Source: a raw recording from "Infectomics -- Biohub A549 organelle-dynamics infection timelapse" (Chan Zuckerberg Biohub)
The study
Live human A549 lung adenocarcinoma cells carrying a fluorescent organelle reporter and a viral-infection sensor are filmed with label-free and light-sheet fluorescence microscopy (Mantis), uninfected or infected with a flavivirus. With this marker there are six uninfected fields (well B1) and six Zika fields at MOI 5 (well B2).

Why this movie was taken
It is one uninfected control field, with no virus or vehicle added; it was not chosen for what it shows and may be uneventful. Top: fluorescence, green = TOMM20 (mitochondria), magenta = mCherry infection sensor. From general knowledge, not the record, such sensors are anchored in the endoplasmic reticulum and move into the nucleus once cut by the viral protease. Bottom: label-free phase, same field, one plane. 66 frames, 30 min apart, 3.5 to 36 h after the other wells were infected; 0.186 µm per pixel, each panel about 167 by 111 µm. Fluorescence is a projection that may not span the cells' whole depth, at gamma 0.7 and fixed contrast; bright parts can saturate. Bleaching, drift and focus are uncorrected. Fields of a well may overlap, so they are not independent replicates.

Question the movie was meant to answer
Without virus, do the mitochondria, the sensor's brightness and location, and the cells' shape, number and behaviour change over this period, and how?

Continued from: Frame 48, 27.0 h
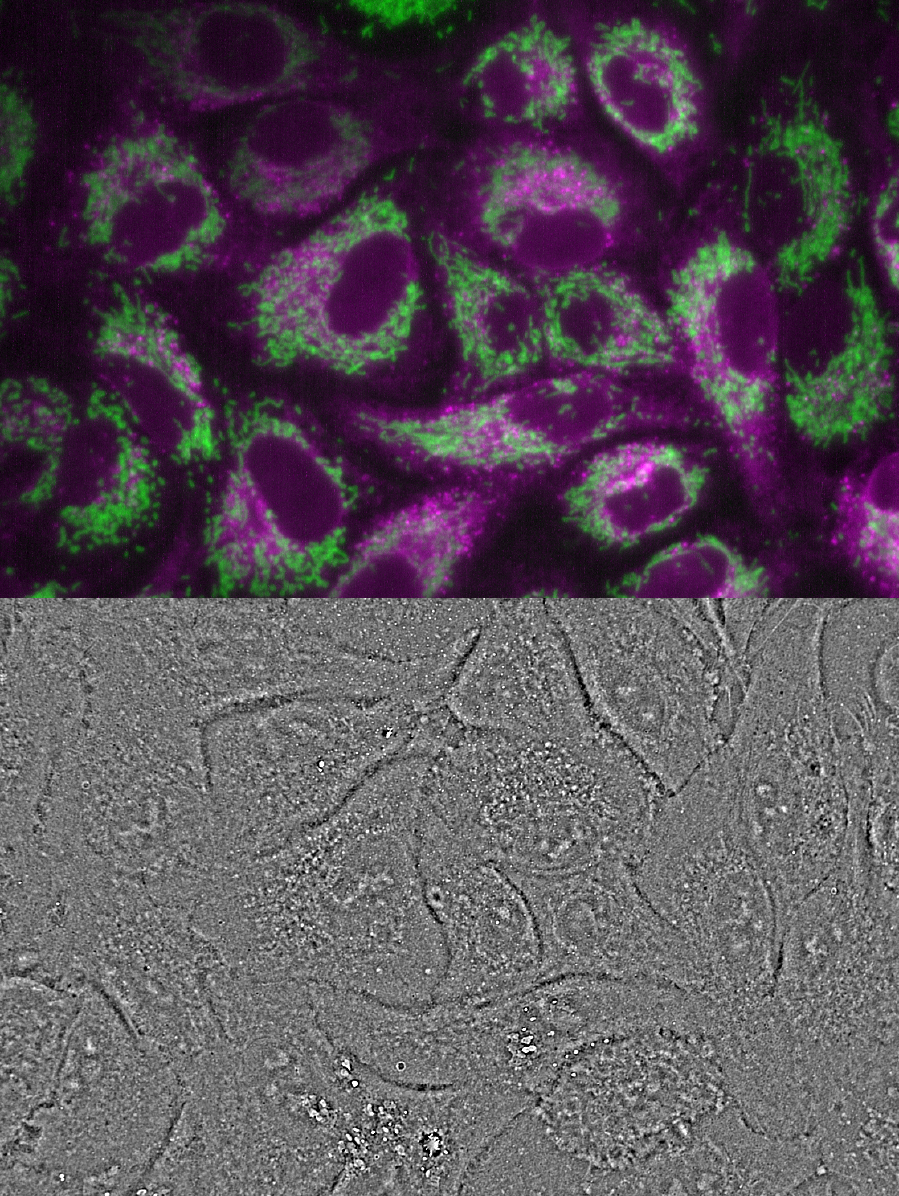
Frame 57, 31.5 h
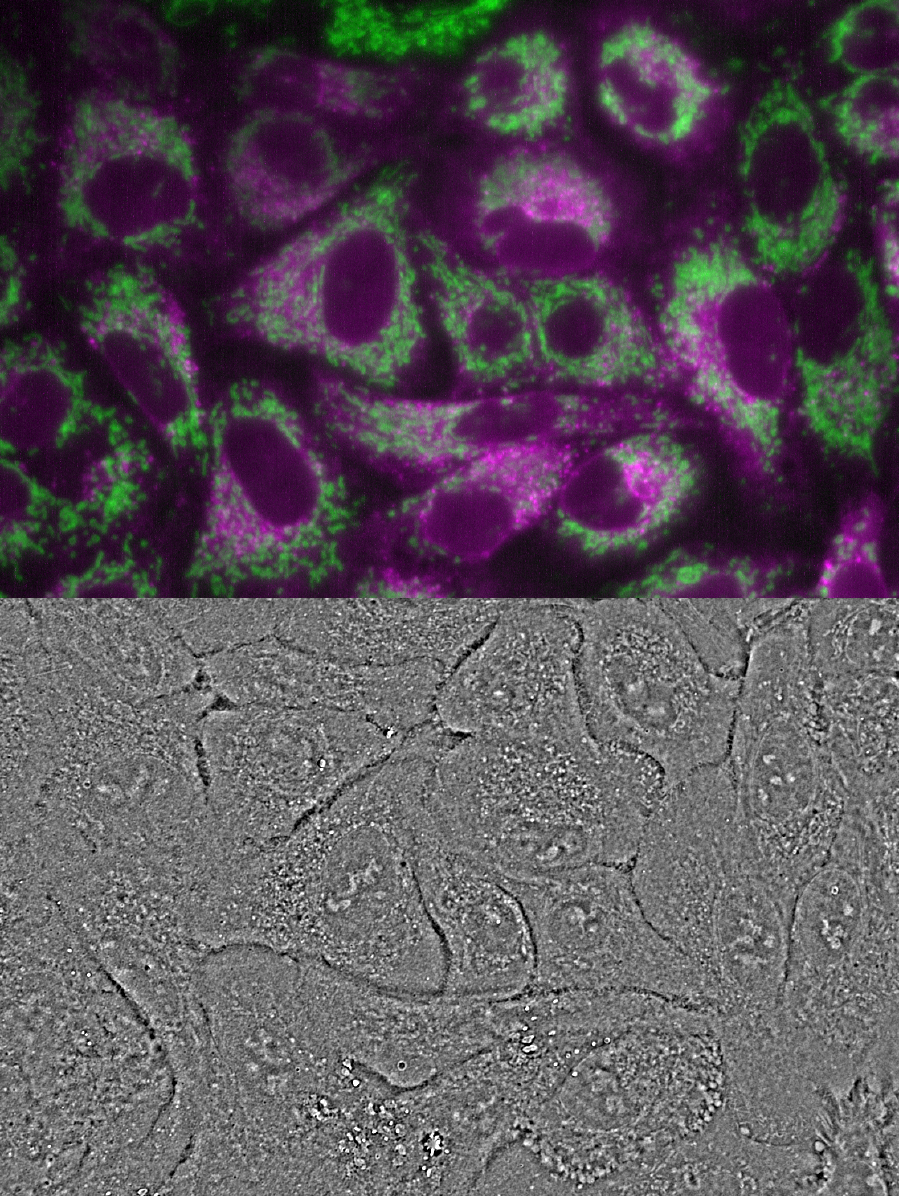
Division continues in the closed sheet, so filling the bare patch has not stopped the cell cycle. The left-margin cell blebs heavily at 27.5 and 28.0 h, and by 29.0 h two small flat cells with haze-filled nuclei lie there, so it probably divided. At the upper margin, the dim-reporter cell that had moved down into the patch is still flat at 28.5 h and is two thick-bordered lobes at 29.5 h, presumably in cytokinesis; its daughters then flatten and rebuild small nuclei. In the upper right corner, a rounded cell enters view at 30.0 h and has split and blebs at 30.5 h; two daughters with perinuclear mitochondria follow by 31.0 h.

The lower-margin daughter's nucleus enlarges while its sensor puncta travel from above it to one end by 31.5 h, still indenting it. The nucleus's long axis appears to turn with them, so the nucleus and its organelle cluster may be rotating together, perhaps through dynein pulling on the nuclear envelope; local reshaping by the cluster is an alternative.

At the lower right, a sensor-rich cell draws inward and by 31.5 h has a spiky margin like retraction fibres; mitosis, motility and early death remain possible. Interphase nuclear sensor shows no clear rise; softer mitochondria at 31.5 h may reflect focus.

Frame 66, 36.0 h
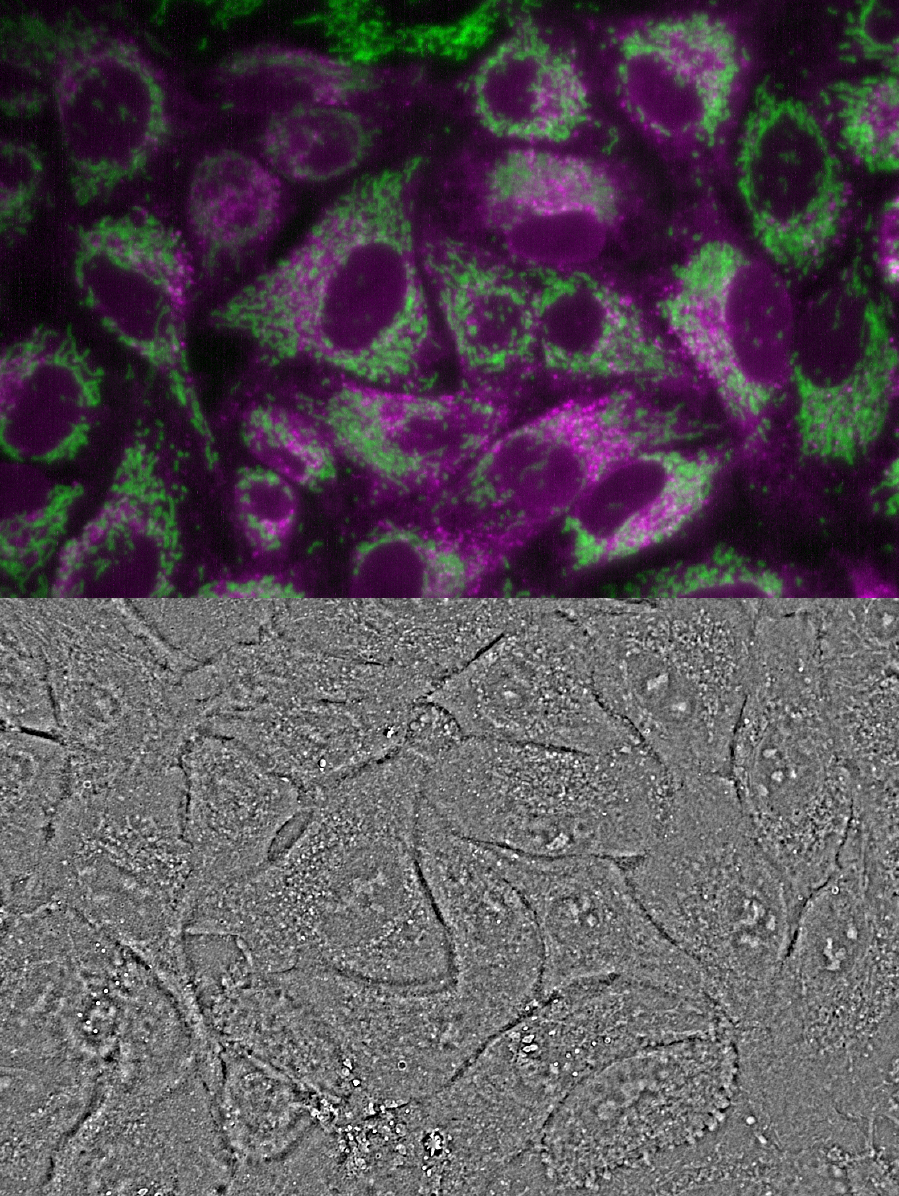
The closed sheet is still cycling at the end of the movie: two more cells divide. The dim-reporter cell that wedged into the bare patch is flat at 32.5 h, contracts at 33.0 h as its nuclear haze fades, rounds at 33.5 h and is two lobes by 34.0 h, with small openings around them; the daughters then flatten and rebuild haze-filled nuclei. The lower-left cell is still flat at 34.5 h, its sensor puncta gathered around its nucleus as before the 15.5 h mitosis. It is a sphere with short, scattered mitochondria at 35.0 h and two small daughters by 35.5 h, whose mitochondria curl around compact nuclei by 36.0 h. An elongated neighbour extends a mitochondria-filled tail alongside them, probably into vacated space.

The lower-margin daughter's puncta keep travelling the same way, from one end of its nucleus to the long side opposite where they lay at 29.0 h, and the indentation relaxes by about 35.0 h: again a reversible deformation. The spiky cell at lower right moves mostly out of view without visibly rounding, so its fate is unresolved. Sharper mitochondria support a focus effect at 31.5 h.

Without virus, then, mitochondria repeatedly reorganise with division and movement, but interphase nuclear sensor shows no sustained rise.

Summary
These uninfected A549 cells grow by linking migration, division and organelle transport. Flat interphase cells keep tubular TOMM20-labelled mitochondria around the nucleus. They extend protrusions that sensor-filled cytoplasm often enters before mitochondria, which presumably follow along microtubules. Before division, mitochondria shorten and scatter, the cell rounds on retraction fibres, and nuclear sensor haze disappears, consistent with envelope breakdown. Both daughters inherit mitochondria and sensor puncta. Within one to a few hours they flatten, refill their nuclei with haze and rebuild perinuclear networks.

I count twelve clear divisions, splitting by about 4.0, 5.0, 7.0, 9.0, 10.5, 11.0, 16.0, 26.0, 29.5, 30.5, 34.0 and 35.5 h, plus four probable ones at the margins, near 4.0, 18.0, 22.5 and 28.0 h. Meanwhile cells close the bare substrate: it is enclosed by 17.5 h and covered by 24.0 h. Its margins advance by turns, first mainly from below, then from the wedging cell's corner, last from the opposite end, so crawling by several cells explains closure best. Both dim-reporter cells that filled it later divide (29.5, 34.0 h). Small slits between cells at 36.0 h lie where the last of these rounded up. I saw no clear death; one spiky cell left the view after 31.5 h.

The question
The movie answers this partly. Mitochondria stay mostly tubular and perinuclear in interphase (3.5, 14.0, 22.5, 36.0 h), with reversible changes during division (3.5–4.0, 10.0–12.0 h) and movement (8.0, 20.5 h). The field's mean TOMM20 signal falls about 20% although cells fill the field, which bleaching could explain. Sensor haze occupies cytoplasm and nuclei from 3.5 h, leaves mitotic nuclei (8.5, 25.5 h) and returns. In five interphase nuclei followed for 15 to 32 h it shows no sustained rise and mostly stays below the surrounding cytoplasm. In one Zika field, two nuclei measured the same way were about three to seven times brighter than their cytoplasm between 18 and 28 h. The field's mean sensor signal does rise, but partly because cells fill it, and its step at 18.5 h appears in three other fields of both wells too, so it is instrumental; whole-cell brightness stays unresolved. Cells change from a patch with a free edge to a sheet, and visible nuclei rise from roughly fifteen to about twenty-five through division and migration. One field cannot establish the uninfected range.

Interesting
First, nuclear mCherry is present without virus and refills after mitosis (4.0, 8.0, 26.5 h). It may be free or spontaneously cleaved sensor, or out-of-focus cytoplasm; unexpected nuclear mCherry is also reported in HeLa cells (PMC13399571). I am confident of the haze, not its source. Confocal sections, immunoblotting and a cleavage-resistant sensor would separate these.

Second, sensor puncta, possibly lysosomes, lie in reversible nuclear indentations (12.0–16.0, 27.0–35.0 h). Around division they first lie on more than one side of the chromosomes (9.0, 16.0 h), then gather on one side, often but not always away from the sister. In one daughter the cluster travels nearly half a turn around the nucleus between 29.0 and 34.0 h, and the nucleus's long axis seems to turn with it. Nuclear rotation or centrosome-directed dynein transport is plausible; confidence is moderate for the movement and low for the mechanism. LysoTracker, centrosome and DNA markers and dynein inhibition would test it.

Third, the central sisters born by 11.0 h still look small at 36.0 h and have not visibly divided. Crowding or small birth size may delay growth and the cell cycle. Confidence is low from one pair; FUCCI, volume measurements and density-controlled lineages would test it.

